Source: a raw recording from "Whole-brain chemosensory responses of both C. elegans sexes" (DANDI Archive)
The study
Adult hermaphrodites and males of a NeuroPAL strain with GCaMP6s in all neuronal nuclei are held in a U-shaped microfluidic trap. Food, pheromone, odour, salt, osmotic and toxic cues flow past the nose in random order, 15 s each, then 45 s of buffer, to compare responses across the brain between the sexes.

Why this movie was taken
It is one recording of many, not chosen for what it shows. One adult hermaphrodite gets 100 mM NaCl (low salt) from 15.0 to 30.1 s, its first presentation in the recording, with buffer before and after. Left panel: whole field, head left with nose up, tail right, mid-body out of view; green is GCaMP6s (brighter means more calcium), magenta a calcium-insensitive red marker of neuronal nuclei; 0.4 µm per pixel. Small specks along the body can be gut autofluorescence. Right panel: the same head enlarged 2x, GCaMP6s alone in gray. The clip runs 0 to 59.77 s, 160 frames about 0.38 s apart. Each frame is a maximum projection of 23 smoothed spinning-disk planes, so nuclei at different depths can overlap. Contrast is fixed; motion and bleaching are uncorrected; individual neurons are not labelled.

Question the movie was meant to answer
Does GCaMP6s brightness change in any head or tail nuclei during or after the salt pulse, and if so where and when?

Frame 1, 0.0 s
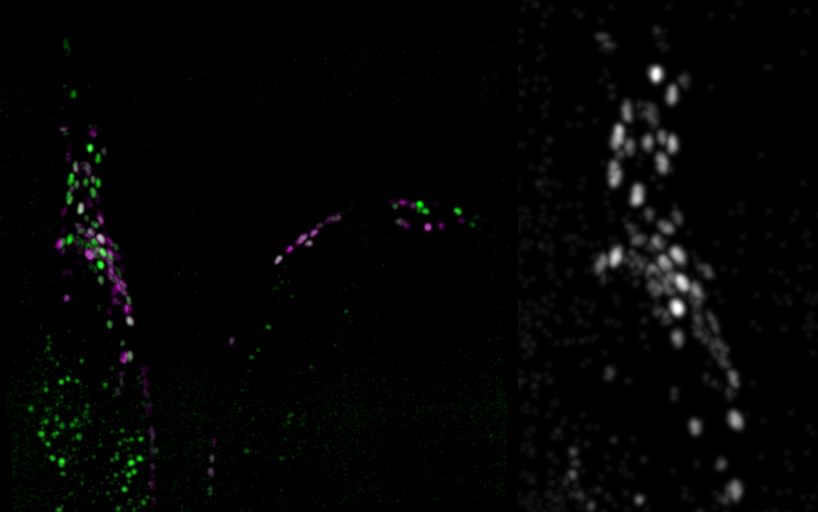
This worm's nervous system is a nearly fixed set of neurons, 302 in a hermaphrodite, mostly gathered into ganglia around the pharynx, with a smaller group in the tail joined to them by the ventral cord. Amphid sensory neurons send dendrites to the nose, where their cilia meet the passing fluid, and pass signals through the nerve ring to interneurons and motor neurons; phasmid neurons sample chemicals at the tail. In other work, the ASE pair dominates salt sensing: ASEL is excited by rising NaCl and ASER by falling NaCl (PMC6333676). The coming pulse therefore tests both onset and removal, and how far each signal spreads.

For now the nose is in buffer, before any salt. Anterior-ganglion and pharyngeal nuclei form the looser group toward the nose, denser ganglia lie behind, and a chain of nuclei, probably including ventral-cord motor neurons, trails toward the body. The signal labelled GCaMP6s and the marker labelled calcium-insensitive are both uneven, and each picks out a different set of bright nuclei. Expression level and overlap in depth also set brightness, so only change over time can reveal activity, and it should also confirm which of the two signals carries calcium. The mid-body speckle is probably gut autofluorescence.

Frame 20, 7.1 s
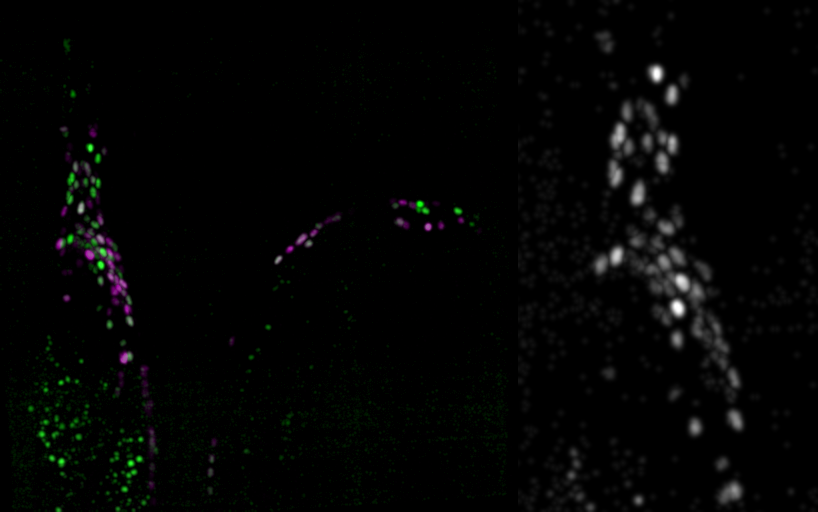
The network is already active in buffer, with head neurons moving in opposite directions. A nucleus at the front of the dense ganglia dims by about a third in the GCaMP6s-labelled signal over 7 s, a smaller nucleus beside it dims similarly, and one behind the ganglion chain fades more slowly. Meanwhile, several nuclei along the chain and one beside the anterior ganglion climb to as much as twice their starting level. Bleaching cannot raise some cells while neighbours fall, and the head stays still, so these are probably spontaneous calcium changes, some cells settling from an earlier active period and others being recruited.

The changes appear most strongly in the marker labelled calcium-insensitive, where they are smooth and calcium-like. The GCaMP6s-labelled signal follows the same cells with swings about a tenth as large, as leakage between detection channels would give. The two labels are therefore probably exchanged, and I take the marker that changes as the calcium report. The brightest nuclei of the GCaMP6s-labelled signal, including the one near the nose, hold steady, but that may only reflect a stable structural label. Salt has not arrived, so this drifting activity is the background against which the pulse must be judged.

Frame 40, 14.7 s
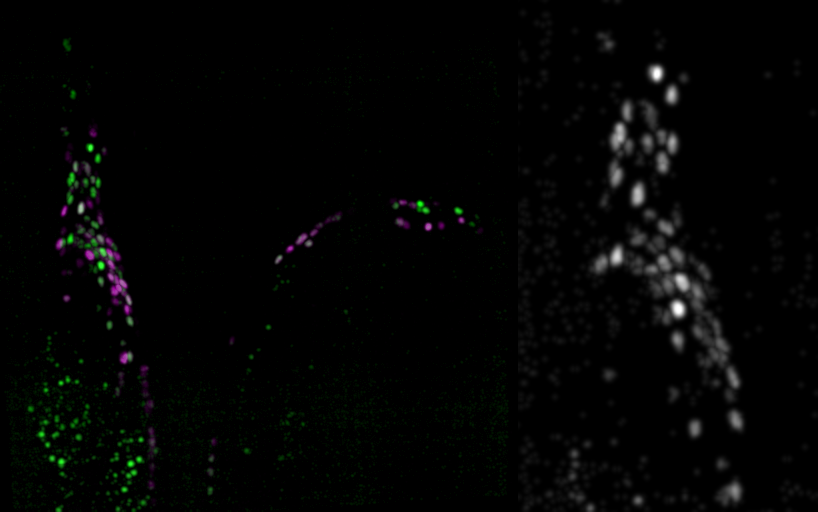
The head ganglia are still changing in buffer right up to salt arrival. In the calcium-like signal, which is the marker labelled calcium-insensitive, the front ganglion nucleus keeps falling with a slowing decay. The chain nuclei that were climbing level off, and the one beside the anterior ganglion reaches about three times its starting level. The nucleus at the rear end of the ganglion chain starts from a low level near 7 s and more than doubles by 14.7 s; even in the GCaMP6s-labelled signal it gains nearly half. A nucleus behind the head rises to a peak near 10 s.

These slow, smooth, cell-specific rises fit spontaneous activity in interneurons or motor neurons, many of which signal with graded potentials. In the tail, one nucleus brightens steadily while others fade. The brightest nuclei of the GCaMP6s-labelled signal stay level, which fits a stable label more than silent neurons. The baseline is therefore not flat, and a change that straddles 15.0 s cannot be credited to salt. Only an abrupt bend soon after the switch would stand out.

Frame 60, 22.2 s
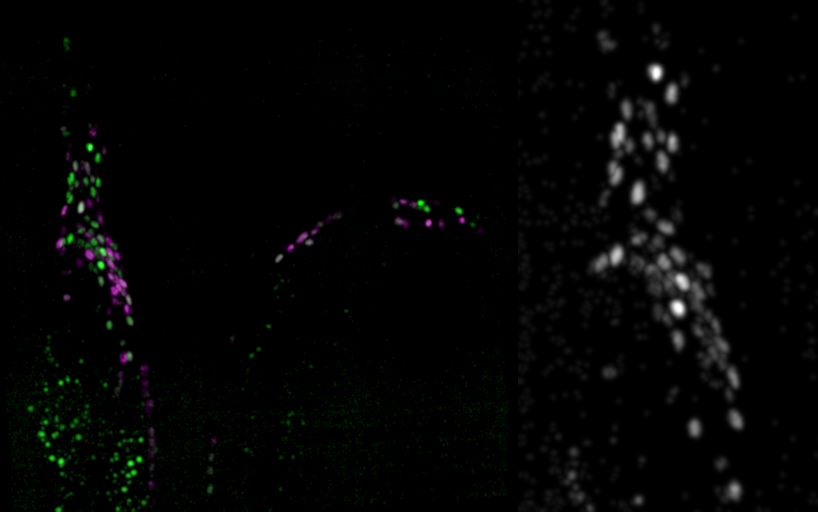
A few neurons respond briefly as salt reaches the nose. In the calcium-like signal, two nuclei about 7 µm apart in the middle of the dense ganglia brighten abruptly, one by about half at 16.2 to 16.5 s and the other to more than twice its level by about 17 s. A dimmer nucleus beside them rises with them. All relax to near baseline by about 21 s, although salt is still flowing. A fast rise 1 to 2 s after the switch, followed by adaptation, is what a sensory ON response would look like. In other work, ASEL gives a transient to 100 mM NaCl (PMC8429449), so ASEL is a candidate, but these nuclei are unnamed and could include a partner neuron or two overlapping cells.

The response is small and local. The GCaMP6s-labelled signal, probably the structural one, hardly registers it. The nucleus behind the head that peaked earlier is now falling, but its decline began about when salt arrived or just before, so the cause is open. The rising tail nucleus keeps its pre-salt trend, and a single tail nucleus shifts sharply at about 22 s, probably pulled by a local muscle contraction.

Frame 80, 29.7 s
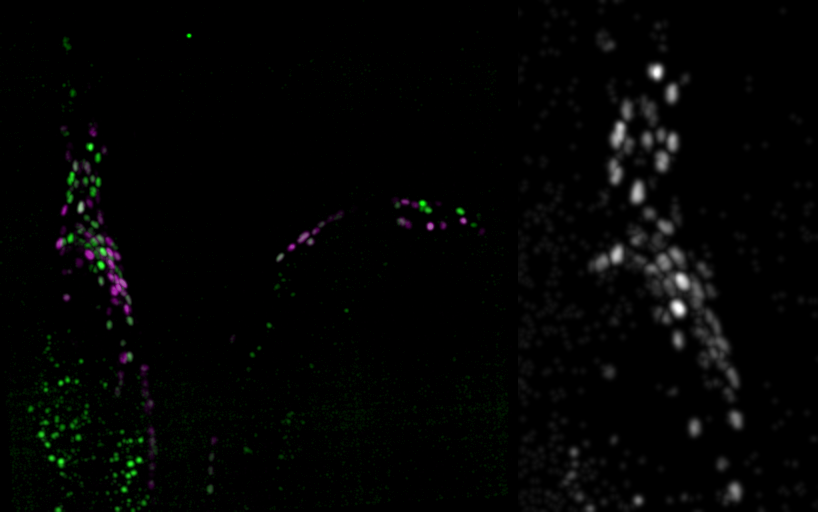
The nuclei that answered salt onset are back at baseline for the rest of the pulse, so these cells report the change in salt rather than its presence. The response does not build into a broad wave across the head. The largest head change is a fall: the nucleus at the rear of the ganglion chain, high since before salt, drops to less than half of its plateau in the calcium-like signal, and the GCaMP6s-labelled signal shows a matching, smaller dip. It rose before salt arrived, so its fall is more likely the end of a spontaneous active period than a salt effect. The chain nuclei stay on their plateau, and the nucleus behind the head continues its slow decline.

In the tail, one nucleus continues the climb it began before salt, and a second, flat until about 20 s, nearly doubles by 29.7 s. Its slow start about 5 s into the pulse could be a downstream effect, but in a tail that was already changing, coincidence is as likely. If ASER was quietly suppressed by salt, which these frames cannot show, the return to buffer should excite it.

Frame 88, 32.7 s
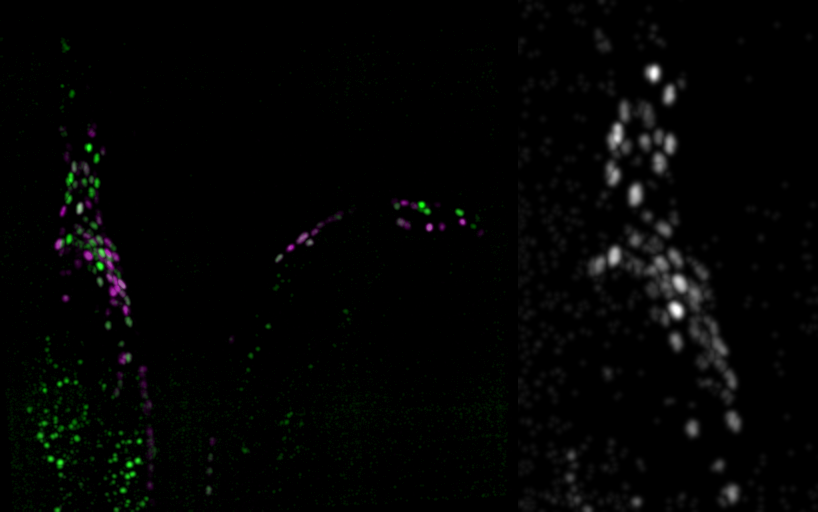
Removing the salt starts a response in a cell that also answered its arrival. In the calcium-like signal, one of the two mid-ganglion nuclei steps up by about 40% at 31.2 to 31.6 s, roughly a second after the switch, close to its delay at onset. Its partner rises only slightly, and a very dim nucleus nearby begins to climb. The match in delay at both edges makes chance unlikely for this cell and points to sensory input. In other work, ASER is excited when NaCl falls, so ASER or a neuron it drives could be involved; a projected nucleus that responds at both edges could also be two overlapping cells.

Most other head nuclei have not yet changed. A saturated nucleus in the middle of the ganglia stays close to its ceiling, and the GCaMP6s-labelled signal shows little because it probably carries the structural label. At 32.3 to 32.7 s the whole head shifts by about 0.7 µm, so the worm moves a little just as the response gets under way.

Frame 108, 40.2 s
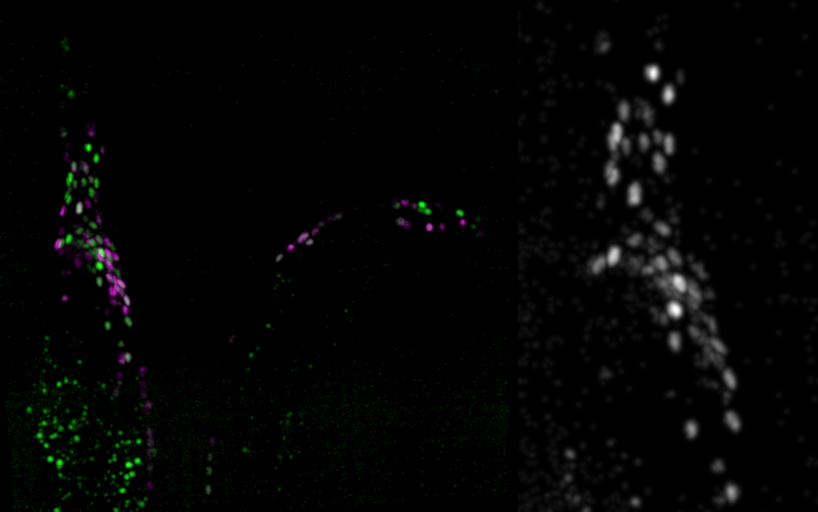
The return to buffer now produces a clear off-response in the head ganglia. From about 33 s the mid-ganglion nuclei that answered salt onset rise again, far more strongly: in the calcium-like signal, one roughly doubles from its first step and reaches its display ceiling by about 37 s, while its partner triples to a peak at 35 s and then decays. Two dimmer nuclei near them rise in the same 2 s, and a third peaks near 38 s. A neighbour that had sat at its ceiling falls to about a third of it, and even its GCaMP6s-labelled signal roughly halves.

Excitation of several cells with suppression of one fits a sensory signal passed to interneurons. In other work, falling NaCl excites ASER, whose glutamate activates AIB and favours turning (PMC6333676), so ASER and AIB are candidates, though the movie does not name them. The main rise starts about 3 s after the switch and just after the small head movement, so a switch of brain state triggered by salt removal, or coinciding with it, could contribute. From about 35 s the nucleus at the rear of the chain also climbs again, but it did so earlier in plain buffer, so its timing is weaker evidence.

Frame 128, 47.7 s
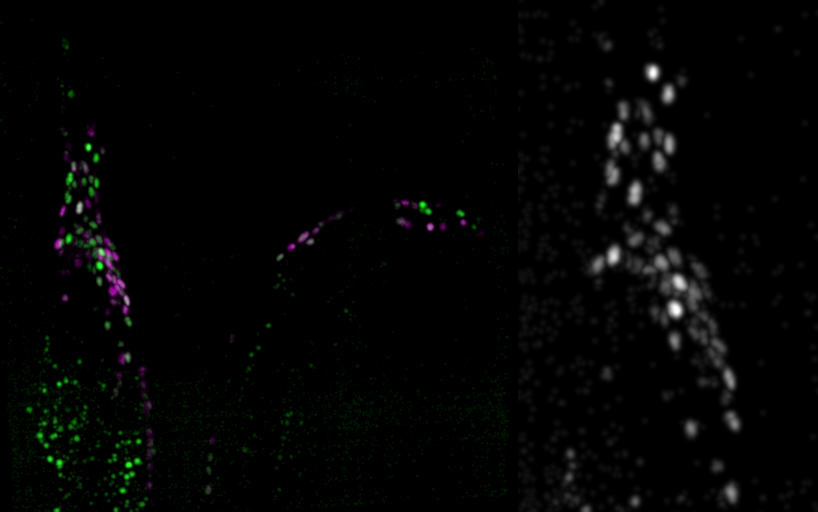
The off-response is fading, at a different pace in each cell. In the calcium-like signal, the mid-ganglion nucleus that reached its ceiling falls by about a quarter, its partner halves and is near its pre-salt level, and one of the dim nuclei gives a second small peak near 43 s before dropping back. The suppressed neighbour keeps sinking, so its inhibition or loss of input outlasts the excitation. Such staggered recovery suggests a chain of cells, some adapting quickly to the new salt level and others holding the change, though calcium clearance may also differ between them.

Two other cells are active on their own schedules. The nucleus at the rear of the ganglion chain reaches a second plateau like the one it held around salt onset, about 30 s earlier, which looks more like slow spontaneous cycling than a salt response. A nucleus near the nose roughly triples to a peak near 48 s, having shown a smaller hump at about 25 s. In the tail, the nucleus that climbed through the pulse is declining, and one tail nucleus again shifts abruptly at 46 to 47 s, probably with a muscle contraction.

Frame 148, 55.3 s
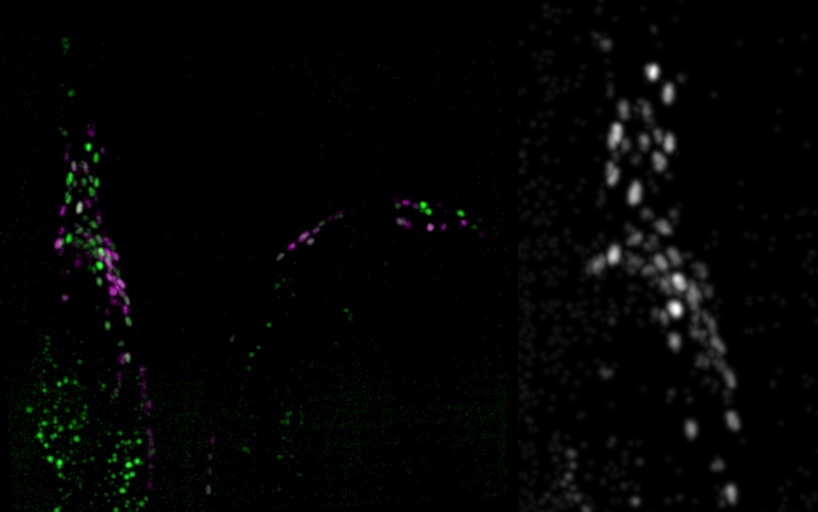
The network is moving away from its off-response while spontaneous activity goes on. In the calcium-like signal, the slower mid-ganglion nucleus is still well above its pre-salt level, its partner is close to baseline, and the suppressed neighbour stays low. The clearest change is at the rear end of the ganglion chain, where the nucleus leaves its plateau and falls by about half from 48 to 55 s; the GCaMP6s-labelled signal shows the same fall at about a third. This is the second such fall, after the one that began late in the salt pulse, and it repeats at an interval of about 30 s. A repeating rise and fall fits slow cycling in a motor or command neuron better than a response to salt.

The nucleus near the nose that peaked near 48 s loses about half its signal, while a dim nucleus at the side of the ganglia brightens by more than half. Several tail nuclei continue to decline slowly. Late, unsynchronised changes in opposite directions are what an awake but trapped nervous system would give between stimuli, and bleaching would not raise any of them.

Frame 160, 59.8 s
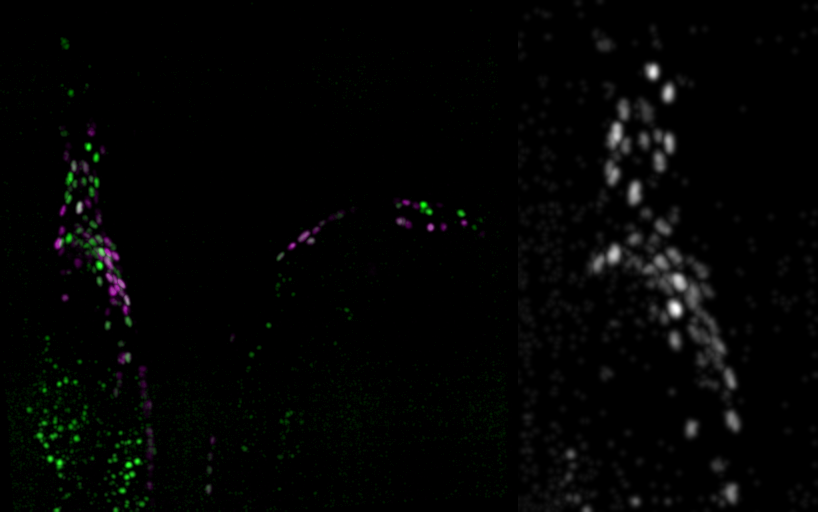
The network ends the clip in buffer but not at rest. In the calcium-like signal, the nucleus at the rear of the ganglion chain starts a third rise near 58 s, supporting a slow spontaneous cycle. In the tail, a nucleus at the front of the ganglia jumps from a moderate level to its display ceiling at 56.4 to 56.8 s and then decays over about 3 s. A nearby tail nucleus shifts sharply at the same moment, so this may be a motor event with muscle contraction, in which the cell could drive the movement or sense it. It comes 26 s after salt removal and cannot be tied to salt. A bright point beside the anterior ganglion at 56.8 s lasts one frame where no nucleus lies, so it is probably a detector or cosmic-ray hit.

The salt response itself has largely run its course: the faster mid-ganglion nucleus is near baseline, the slower one is still raised by more than half, and the suppressed neighbour has not recovered. This worm therefore shows a small, brief response to salt onset and a stronger, longer one to its removal, in a few head neurons. Naming those cells and repeating the pulse would test whether they include ASEL, ASER and AIB.

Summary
Amphid neurons sense chemicals at the nose and pass signals through the nerve ring to interneurons and motor neurons, while the tail ganglia hold a smaller group. In this recording the smooth, calcium-like changes appear in the marker labelled calcium-insensitive. The GCaMP6s-labelled signal follows them about ten times more weakly, so the two labels are probably exchanged. From 0 to 15 s, in buffer, front ganglion nuclei fade while nuclei along the ganglion chain rise. Within 2 s of salt onset, two mid-ganglion nuclei and a dimmer one brighten briefly, one to over twice its level, and relax by about 21 s. After the return to buffer, one of them steps up near 31 s; from 33 s the group rises strongly while a neighbour is suppressed. These signals fade at different rates to 59.8 s. A chain nucleus cycles about every 30 s, and a tail nucleus fires near 57 s with a tail twitch.

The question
Yes, if the calcium-like signal is GCaMP6s, but only in a few head nuclei. At onset (16 to 17 s), two nuclei in the middle of the dense ganglia rise by about 50% and 130% and adapt during the pulse. After removal, one gains about 40% near 31 s and then reaches its display ceiling by 37 s; its partner triples by 35 s, dimmer neighbours rise, and another nucleus falls from its ceiling to about a third by 40 s. Read only in the GCaMP6s-labelled panel, these events nearly vanish, except that the suppressed nucleus roughly halves. Two other worms given the same salt also show changes in several head nuclei within seconds of onset in the same marker. Tail nuclei change during the clip, but slowly, from before salt, or with twitches, so none is clearly salt-driven. One presentation cannot separate a salt-driven network switch from a coincident spontaneous one.

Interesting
1. The marker called calcium-insensitive carries the activity. It rises and falls severalfold in single nuclei, neighbours move oppositely, and the other signal tracks it at about a tenth of the size, in this worm and five others. I am fairly sure the labels are exchanged with some leakage between channels. The raw channel order or the filter settings would settle it.

2. Removal evokes a larger response than onset, in overlapping nuclei. In other work, ASEL is excited by rising NaCl, and ASER by falling NaCl, with ASER driving AIB (PMC6333676). The nuclei may be these cells, overlapping left and right partners, or neurons that detect change in either direction. I am fairly confident in the timing and unsure of identity. NeuroPAL names, single planes and repeats against buffer-only switches would test this.

3. The nucleus at the rear of the ganglion chain rises before salt, again from about 35 s and again near 58 s, roughly every 30 s. In other immobilised worms, command and motor neurons form opposed, slowly alternating groups (PMC13661047). I am fairly sure it cycles, but unsure which cell it is. Longer traces alongside AVA and RME would show whether it follows that state, and whether salt removal resets it.

